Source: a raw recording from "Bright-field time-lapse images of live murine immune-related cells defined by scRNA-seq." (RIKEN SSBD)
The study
Single live mouse cells were filmed in bright field, then isolated by an automated cell picker and profiled by single-cell RNA sequencing, which gave each cell its type. One set covers three cell lines (T cell, leukemia, hematopoietic progenitor), the other primary blood CD4+ T, CD8+ T and B cells. The collection pairs label-free movies with sequencing-defined identity.

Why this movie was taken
It is one recording of many, not chosen for any event. It shows one cell assigned to the T cell line, apparently imaged in a mixture of the three lines (inferred from the file name). No treatment or control is recorded; medium, temperature and substrate are unknown. Nikon Ti2-E, 20x objective, one focal plane, greyscale transmitted light; there is no marker, and brightness is optical contrast that depends on focus. 30 frames, 1 min apart, 0 to 29 min. The field is 32 x 32 µm, enlarged 4x from 100 x 100 pixels (0.08 µm per pixel as shown), so fine detail is limited. The crop appears re-centred on the cell in each frame (inferred), so travel across the dish cannot be read.

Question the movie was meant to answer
What do the outline, shape and internal texture of a cell of this type look like in bright field, and how, if at all, do they change over 29 min?

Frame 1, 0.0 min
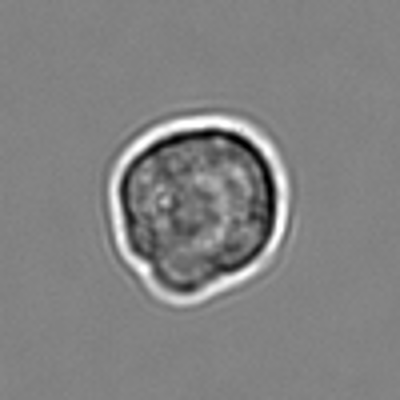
This is a single mouse lymphoid cell, about 12 to 13 µm across, which sequencing later assigned to the T cell line. That is large beside a resting blood T cell (roughly 6 to 8 µm in other work) and fits a proliferating line. Its outline is set by the plasma membrane and the actin-myosin cortex beneath it, which pulls the cell toward a sphere against internal pressure. Where the cortex weakens or detaches, cytoplasm can push out as a bleb; where actin polymerises against the membrane, a lamellipodium or pseudopod can form. In lymphocytes the nucleus normally fills most of the cell, leaving a thin layer of cytoplasm with mitochondria and vesicles. With no treatment recorded, the movie probes the cell's spontaneous shape changes and internal movement.

The cell now looks intact, its continuous, sharply refracting edge suggesting a closed membrane. It is mostly rounded, but one broad lobe, 4 to 5 µm wide, bulges out between two shallow notches. The lobe is smoother than the granular cell body, so it probably holds organelle-poor cytoplasm, as in a bleb or blunt pseudopod; one frame cannot say whether it is growing or retracting. A small refractile granule, possibly a vesicle or lipid droplet, lies off-centre. Nuclear borders are not resolved, and I see no cleavage furrow or widespread blebbing that would suggest division or apoptosis.

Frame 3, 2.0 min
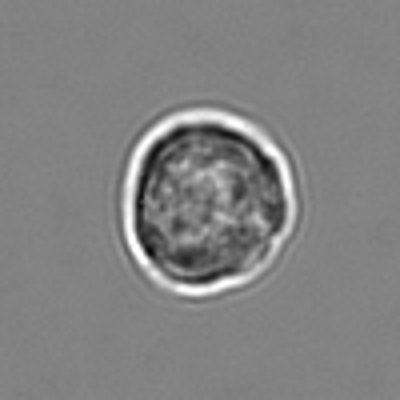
The cell is remodelling its cortex: one protrusion is being absorbed while the neighbouring flank starts to bulge. The original lobe is still there at 1 min, with shallower notches, and by 2 min it has merged into a nearly smooth, rounded margin. This suggests it was shrinking or being levelled rather than growing. A new, low bulge appears on the neighbouring flank from 1 min and is bounded by two small indentations at 2 min, about 5 to 6 µm apart. Beside it, a thin stretch of margin with weak contrast may be a flat lamella or a shallow bleb.

In other cells, blebs expand within about 30 s and are drawn in over one to two minutes as a new cortex forms and contracts (PMC4632591), and in Arp3-depleted T cells the whole cycle takes under a minute (PMC7028084). This pace fits, though actin-driven pseudopods can also turn over this fast. From 1 to 2 min part of the granular pattern inside is kept, so a large roll that merely turned the lobe out of profile is less likely than real reshaping. The granule can no longer be identified with confidence. Overall size is similar, so I see no sign of swelling or lysis.

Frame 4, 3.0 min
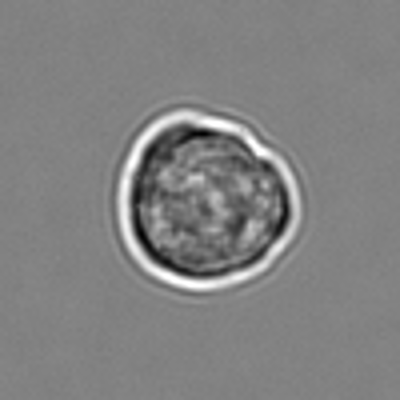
The cell is still deforming its cortex: the low bulge has become a broader, more pointed lobe, and a second protrusion has probably begun on the opposite shoulder. The notch on one side of the lobe has deepened, as if a band of cortex is contracting or holding firm while cytoplasm pushes out beside it. Granular material reaches into the lobe, so it is not an organelle-free bleb. It may be a blunt pseudopod or an older bleb that organelles have entered.

On the opposite shoulder, a smooth, dark crescent now separates the membrane from a curved inner boundary around the granular body. This is what a shallow bleb looks like when membrane lifts off its cortex, though the inner line could also be the nuclear edge. The weak-contrast margin has regained a firm edge, consistent with a transient protrusion being pulled back. Rolling or refocusing could contribute, since the internal texture is again rearranged. Overall size is roughly maintained, so this looks like redistribution of volume, not swelling.

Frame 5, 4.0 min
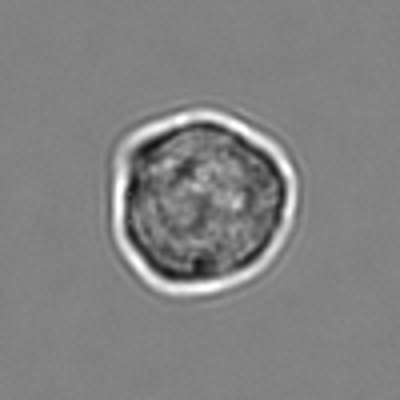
The cell has levelled its main lobe within a minute, and tension now seems spread more evenly around the cortex. The deep notch beside the lobe is gone and the lobe survives only as a gentle curve, leaving a blunt polygon with shallow corners. A constriction that disappears this fast is unlikely to be a cleavage furrow or a stable neck; local actomyosin relaxing while the lobe is pulled back would explain it. Rolling could also take the notch out of profile, and is hard to exclude here because almost none of the internal pattern carries over from the minute before.

On the opposite shoulder, the smooth crescent has narrowed to a dark wedge beneath a blunt corner with a softer edge. If this is the same site, the granular body has moved back toward the membrane as a shallow bleb refills or retracts. The inner boundary did not persist, but a turn or a focus change could hide a nuclear edge too, so neither reading is settled. A small dark pocket now interrupts the granular rim at another margin, perhaps organelle-poor cytoplasm or a new bleb's base. Overall size is similar, so volume still appears conserved.

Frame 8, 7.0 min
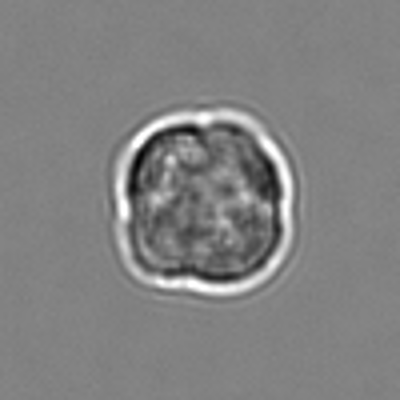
The cell has passed from one brief bulge at a time to several at once, so its cortex now seems to be constricting at separate points. The dark pocket seen at 4 min may have been a new bulge's base: by 5 min a low, soft-edged bulge about 7 µm wide, with a smooth, dark crescent, occupies that margin, and by 6 min it has flattened. The rise and fall fits membrane detaching and being pulled back by a rebuilt actomyosin cortex. However, the bulge is broader than the roughly 3 µm blebs of Arp3-depleted T cells (PMC7028084), so a thin lamella is also possible, and a slight turn could have helped to hide it.

Between 6 and 7 min, shallow notches appear around much of the margin, dividing the cell into about four blunt lobes, and a short dark cleft runs inward from one of them. Local contraction with cytoplasm pushed out between would explain this; folded membrane or rolling could contribute. Notches on several sides, without elongation, argue against a single cleavage furrow, though one frame cannot exclude early division. Overall size is similar and the edge is continuous, so I see no fragmentation or lysis.

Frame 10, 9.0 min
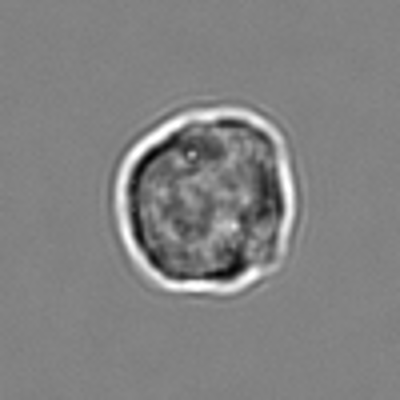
The cell has released most of its constrictions and is now pushing out at one corner, so the four-lobed shape was a passing state of the cortex. The notches did not relax together: by 8 min those on the flanks had softened while one at the end of the cell had deepened beside a small lobe, and by 9 min that notch had flattened too. A cleavage furrow would normally persist and deepen, so the loss of this notch and the shallow one opposite it argues against division.

The new corner protrusion has a faint edge, already weakening at 8 min, and the body's dark border curves inward behind it. It is therefore probably thinner than the body or at another height, like a small lamella or pseudopod; its grainy texture makes a fresh, organelle-free bleb less likely. Beneath the former notch, a sharp refractile granule sits beside a smooth dark patch, possibly a droplet or vesicle near a vacuole or membrane fold. Whether it is the granule seen at 0 min is unclear.

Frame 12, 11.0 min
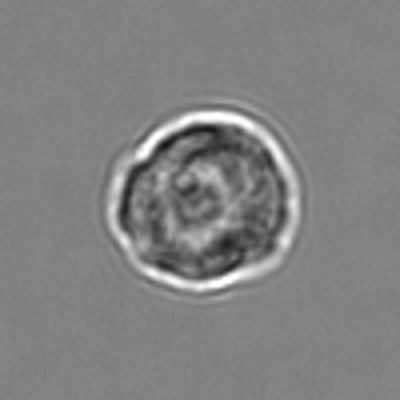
The cell has reabsorbed or filled the corner protrusion and is now bulging on the opposite flank, so protrusion has again switched sites without a lasting front. By 10 min the corner has regained a firmer edge and become a broad, rounded shoulder, as expected if a thin lamella or pseudopod is drawn back or filled with cytoplasm. At the same time the opposite flank dips inward; by 11 min the dip is a sharp step beside a low bulge with a fainter edge. Local cortical contraction pushing cytoplasm out beside it would explain the pairing. Much of the granular pattern inside is kept through these two minutes, so the cell is mainly deforming rather than rolling, apart from perhaps a slight turn.

Inside, a rounded, darker central zone, about 4 µm across, has a paler surround from 10 min, and a dark arc curves above it at 11 min. The zone might be a nuclear fold or an unusually large nucleolus, or partly light focused by the rounded cell body. The arc may be part of the nuclear border or a membrane fold. The granule moves inward and fades, so a small focus change or rotation probably contributes. Size changes little.

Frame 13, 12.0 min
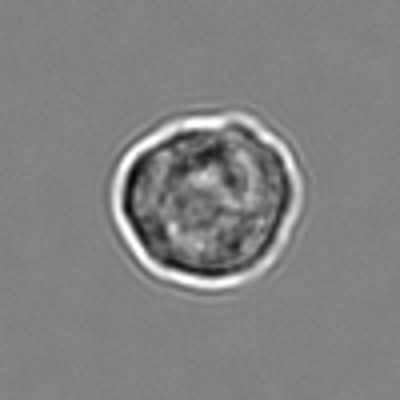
The cell has pulled in or filled its flank bulge within a minute and opened a smaller one elsewhere, so its cortex still yields at one site after another without settling on a front. The step seen at 11 min is gone, and that flank now has a firm, evenly curved edge; the faint-edged margin near the opposite end has also smoothed. The new bulge, about 3 to 4 µm wide and under 1 µm high, has a sharp notch on one side and a pale interior with few granules. A small bleb beside a contracting patch of cortex fits, and the size matches blebs of Arp3-depleted T cells, about 3 µm across (PMC7028084), though a short pseudopod could look similar. Turning in the image plane alone would not explain it, because the bulge lies on the other side of its notch. Much of the internal granular pattern is kept over this minute, so tumbling is unlikely too, and the cell edge itself has changed shape.

Inside, the dark arc has broken into clumps near the bulge's base, weakening its reading as a continuous nuclear border. The central zone persists but is less distinct. Overall size is similar.

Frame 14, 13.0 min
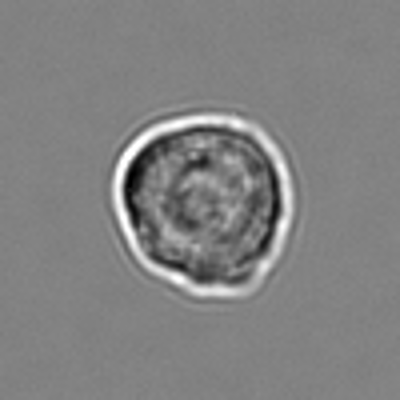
The cell has smoothed away its small bleb-like bulge within a minute and pushed out a larger one on the opposite side. The new bulge is about 6 µm wide and 1.5 µm high, flanked by a notch on one side and a shallow step on the other. The body's dark border turns inward behind both shoulders but is interrupted between them, where grainy material reaches the bulge. Cytoplasm pushing through a weakened stretch of cortex would explain this, with the inward border perhaps marking cortex left behind; a blunt pseudopod remains possible.

The dark clump, a thickened dark flank and much of the granular pattern stay in place, so neither a half-turn in the image plane nor a large tumble is likely.

The central zone is clearer again, partly ringed by a dark arc continuous with the clump. At about 4 to 5 µm across it is small for a whole lymphoid nucleus and large for a nucleolus. A nuclear fold, several structures seen together or light focused by the round body would all fit, so its identity is unresolved. Overall size is similar.

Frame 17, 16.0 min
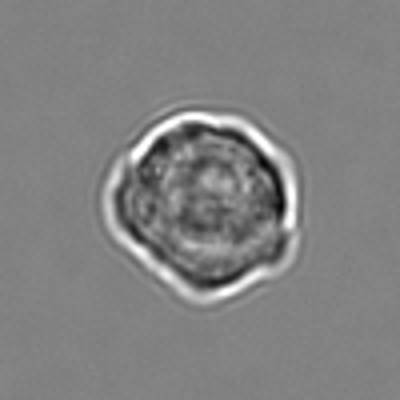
The cell is again yielding at two sites, on nearly opposite flanks, while its earlier bulge is built into the body instead of snapping back. That bulge keeps its place, broadens by 15 min and is a blunt corner at 16 min. The dark border, interrupted across it at 13 min, is continuous there by 16 min, as expected if actin cortex reassembles under a bleb's membrane, though cortex itself is not visible.

The new bulges developed over a minute or two. One starts as a faint-edged step at 14 min, becomes a small corner, then a lobe about 4 µm wide beside a sharp notch. On the other flank, a dark arc lies inside the margin from 14 min, and by 16 min the margin there bulges over about 6 µm. Membrane lifting off cortex fits, but grainy contents and weak edges also allow pseudopods.

The central zone blurs at 14 to 15 min and returns altered, so rotation or focus may contribute and its nucleolar reading weakens.

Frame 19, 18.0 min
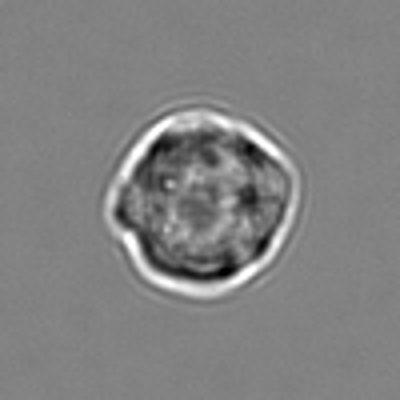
The cell now seems to be shifting a protrusion around its edge rather than only retracting one and starting another. The small lobe loses the notch on one side by 17 min and appears as a lower bulge farther along the flank, with a sharp step now on its trailing side. By 18 min that step has flattened and the same flank ends in a broad, blunt corner still farther along. In some other cells, blebs travel this way, with membrane peeling from the cortex ahead while cortex rebuilds and contracts behind. Separate bulges would fit equally well, because in Arp3-depleted T cells a bleb grows in about 19 s and retracts in about 32 s (PMC7028084), so one can come and go between these frames.

The opposite bulge is smooth at 17 min, then returns smaller with its notch on the other side. The refractile granule shifts by about 1.5 µm by 17 min, then moves only about 0.3 µm by 18 min, and the central zone also stays put, so in-plane rotation alone does not explain the second minute. A pale cap without a dark inner border also appears at another margin, perhaps a thin lamella or shallow bleb. Size is similar.

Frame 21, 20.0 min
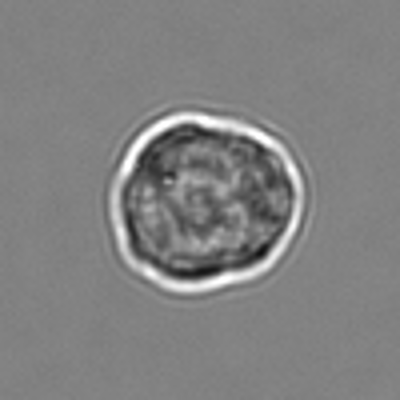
The cell is drawing in its small protrusions and evening out its cortex, while one broad bulge is kept and built into the body. By 19 min the pale cap has become a narrow shoulder with a firm, dark border, as expected if a shallow bleb or thin lamella is recovered. The notched lobe loses its notch and becomes a faint-edged point, which by 20 min is absorbed into a smooth margin.

On the opposite flank, the blunt corner swells into a rounded lobe beside a shallow dip, then stays broad as the dip softens. It widens roughly in place, so this interval adds no support for a travelling bleb. Cortex rebuilding beneath it would explain its persistence.

The granule hardly moves while the margin reshapes, which favours real cortical deformation over whole-cell rolling. The central zone holds to 19 min, then breaks into mottled texture, perhaps from focus or organelle movement. Overall size is similar.

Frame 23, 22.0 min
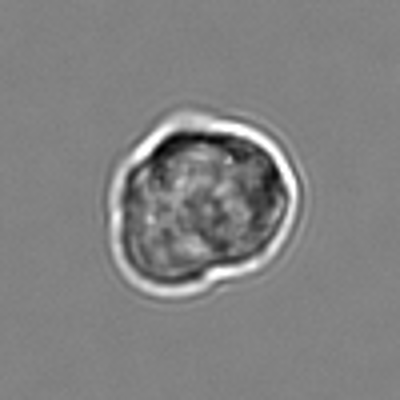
The cell has gone back to constricting its cortex, now at two roughly opposite points, and this sets off one broad lobe that makes up nearly half the body. A shallow dip on one flank persists through 21 min and sharpens into a step at 22 min, when a second, gentler indentation appears across the cell. Local actomyosin contraction would explain both. The cell also stretches slightly, its length-to-width ratio rising from about 1.1 to 1.2 between 20 and 22 min. The span between the indentations is still about 11 µm, and earlier notches relaxed within minutes, so this is weak evidence for a cleavage furrow; only persistence and deepening would support one.

Beside the second indentation, a faint-edged cap about 3 to 4 µm wide rises outside a dark inner border by 22 min, probably a shallow bleb or thin lamella.

The granule stays put to 21 min, then is missing from that place, while bright specks appear 3 to 5 µm away. Identity is uncertain. The internal pattern is only partly kept in this last minute, so some turning or a focus shift is more likely than from 20 to 21 min. Overall size is similar.

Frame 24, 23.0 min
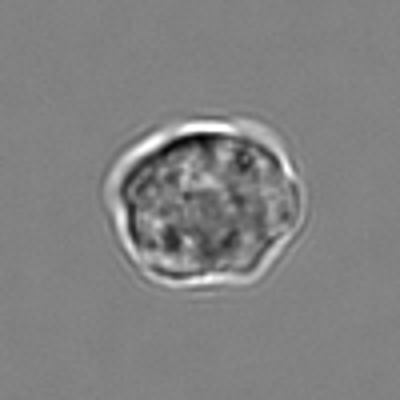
The cell has released both constrictions within a minute and now pushes out at the end away from the former broad lobe. One flank's step has become a shallow dip and the opposite indentation is gone, so the pair did not deepen as a cleavage furrow should. The new lobe is 5 to 6 µm wide and 1 to 1.5 µm high, with a thin, faint edge. The body's dark border stops or turns inward at its shoulders, and grainy material fills it, as in the 13 min bulge. Cytoplasm entering through weakened cortex would explain this; a blunt pseudopod remains possible.

A faint-edged cap about 4 µm wide also lies outside a firm inner border near the new lobe. It may be the earlier cap shifted along the margin or a separate shallow bleb. Edge contrast is weaker around most of the cell in this frame, so focus or cell height has changed and may make these margins look thinner than they are. Nearby, a small dark ring with a bright centre might be a vesicle. The internal pattern is not kept from 22 min, so tumbling could contribute to the apparent switch of sites. The cell is as elongated as a minute earlier, about 1.2 times longer than wide, with similar projected area, which suggests redistributed volume.

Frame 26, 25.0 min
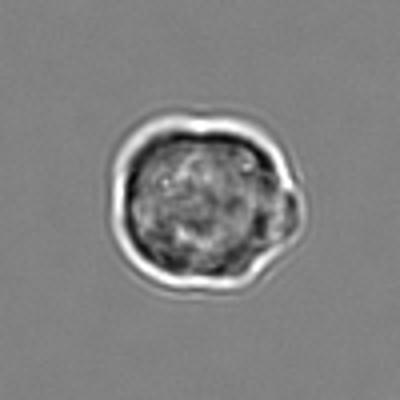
The cell appears to reuse one protrusion site: the end lobe shrinks to a low, faint-edged point by 24 min, then bulges again at nearly the same place by 25 min. It is now about 4 to 5 µm wide and 1.5 µm high, beside a sharp notch. Cortex that was only partly rebuilt there could yield again when the rest of the cell contracts, which would also fit the rounder, firmer-edged body. A pseudopod that paused and restarted is the alternative.

A short dark bar now crosses the lobe's base, with pale, grainy material beyond it. It could be old cortex left behind, or the edge of the nucleus or a membrane fold.

The earlier cap is recovered by 24 min, while another appears briefly on the far shoulder. A bright speck, possibly the ring-like vesicle, keeps its place to within about 1 µm, which argues against a large roll. The rest of the internal pattern is not kept in either minute, however, so a focus shift or partial turn cannot be excluded and the reuse of one site is probable rather than certain. Shallow dips on opposite flanks remain too slight to suggest division.

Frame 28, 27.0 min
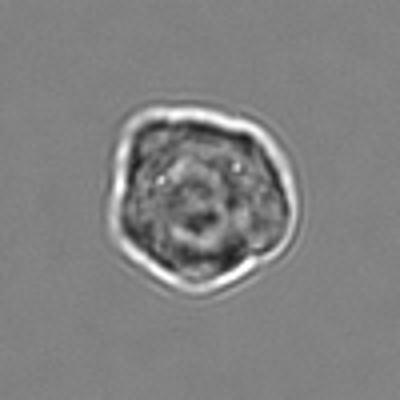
The cell is building its end lobe into the body, then yields into several blunt corners instead of restoring a round outline. By 26 min the lobe is broader at its base, and by 27 min it is a wide curve with grainy contents like the body's. The dark bar across its base fades as a dark inner border strengthens along much of its outer edge. Old cortex dissolving while new cortex forms under the advanced membrane would explain this, as in blebs of other cells, but a shifted membrane fold could look similar. The lower shoulder keeps a thin edge and a small step, so recovery there is probably incomplete.

On the opposite flank, a dip appears beside a new shoulder at 26 min, then softens into a blunt corner. Another corner grows where the dark border was interrupted, with pale, grainy cytoplasm reaching the margin.

Two bright specks shift less than 1 µm and stay about 6 µm apart, so rolling cannot explain most of this reshaping. The central zone is again distinct inside a pale surround; its identity remains unclear.

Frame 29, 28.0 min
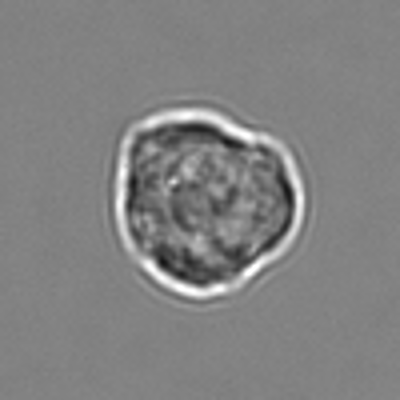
The cell goes on rebuilding its end lobe on one side while yielding again on the other, so recovery and new protrusion run side by side along the same lobe. The lower shoulder, thin-edged at 27 min, now has a firm dark inner border and its step has softened to a shallow dip, as expected if cortex has reassembled there. At the upper shoulder, the margin sinks into a sharp dip up to about 1 µm deep, and just beyond it a small, faint-edged bulge interrupts the dark border. Local contraction with cytoplasm pushed out beside it would explain this pairing; a small pseudopod is possible.

The pale-tipped corner has become a broad curve with dark material reaching the margin, so it was probably filled and built in rather than pulled back. A blunt corner on the flank opposite the end lobe smooths away.

One bright speck shifts about 1 µm, while the other disappears and the central zone blurs, so defocus or slight tumbling may contribute. Overall size is similar.

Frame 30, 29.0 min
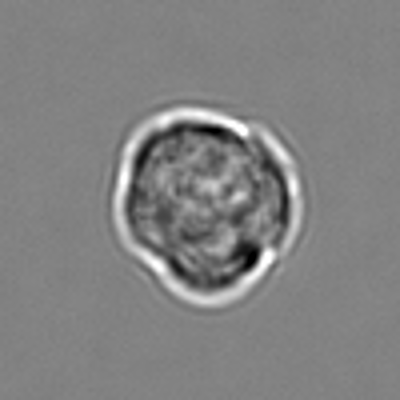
The cell yields at both shoulders of its end lobe and sets off a second, blunt lobe beside it, so contraction and protrusion continue to the last frame. At the upper shoulder, the sharp dip fills to a small step as the bulge beside it widens, and a beaded dark line now curves inward behind it, possibly old cortex or a membrane fold. At the lower shoulder, the firm border gives way to a thin, faint edge beyond a sharp step, with a dense dark patch just inside the step. Between that step and a deepened dip on the next flank, the former broad curve now stands out as a lobe about 7 µm wide and 2 µm high. Local contraction pushing cytoplasm into weakly supported margin would explain these changes; pseudopods remain possible.

The bright speck disappears and another appears about 5 to 6 µm away, and the internal pattern is not kept, so tumbling or defocus probably contributes to this last change.

Across 29 min, the cell kept a continuous edge and similar size while protrusions changed sites, without a lasting front, a sustained furrow or fragmentation. This suggests a live, restless cortex rather than sustained polarisation, although recentring hides any migration.

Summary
This single T-line cell behaves as a pressurised body held by an actomyosin cortex that repeatedly gives way and recovers; neither actin nor myosin is labelled, so that mechanism is inferred from shape. A lobe present at 0 min merged into the margin by 2 min, and another levelled between 3 and 4 min. Constrictions divided the outline into about four lobes at 7 min, then relaxed by 9 min. Most bulges came and went within one to two minutes, whereas those first seen at 13 and 25 min were kept for several minutes as a dark border strengthened across them. Paired indentations at 22 min, when the cell was most elongated (about 1.2 times longer than wide), were gone by 23 min, which argues against a cleavage furrow. From 23 min protrusion recurred at one end, and at 29 min that lobe's shoulders were yielding while a second lobe stood out beside it. The edge stayed continuous and projected area varied by only about 5% either way, so volume was probably redistributed. Internal detail carried over well in some minutes (8 to 13, 15 to 16, 18 to 19, 20 to 21 and 25 to 26 min), where reshaping is most secure. Between 2 and 4, 13 and 15, 22 and 25, and 28 and 29 min it did not, so turning or refocusing may contribute. No lasting front formed, although recentring hides migration.

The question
The movie answers this partly. The outline is clear: a rounded cell about 12 to 13 µm across, with a sharply refracting edge interrupted by one to four blunt lobes, shallow notches and faint-edged caps. It changes within a minute or two, as the frames at 0, 7, 16, 23 and 29 min show, yet never elongates strongly or divides. The internal texture is granular, with occasional refractile specks and an intermittent darker central zone (clear at 10, 11, 13, 18, 19 and 27 min). That zone lies close to the cell's centre, so light focused by the round body may contribute, and the nucleus is not identified. Two other T-line cells from the same collection are also large and rounded, with changing blunt bulges and caps. Two leukemia cells differ: one has an irregular, polarised outline, the other is smooth with a ragged tuft at one end. A smaller progenitor-line cell also shows corners and caps, so these features are not unique to the T line, and so few cells cannot show what is typical.

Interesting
1. Some bulges vanish within one to two minutes while others are kept and gain a dark border, and size does not separate them. The lobes lost by 2 and 4 min (about 6 and 8 µm wide) and the bulge lost by 6 min (about 7 µm) were as broad as the one kept from 13 min (about 6 to 7 µm). Whether cortex regrows in place or pulls the membrane back may decide, but the border is a refraction effect that also varies with edge slope and focus. In Arp3-depleted T cells a bleb grows in about 19 s and retracts in about 32 s (PMC7028084), so a kept bulge could even be several in succession. Confidence is moderate for the pattern, low for the cause. Image labelled membrane, F-actin and myosin II every few seconds, with and without blebbistatin.

2. The same end yields repeatedly from 23 to 29 min, after earlier protrusions had switched sites. This could be a persistently weak cortex or early polarity. Confidence is low, because tumbling may reorder the margin. Track phosphorylated ERM reporters or the uropod and centrosome in 3D, keeping stage coordinates.

3. One lobe seems to move along its flank from 16 to 18 min, with a step behind it. This could be a travelling bleb, but separate bulges fit too, so confidence is low. Fast imaging with membrane and actin labels would separate them; testing adherent against non-adherent substrates would show whether contact matters.

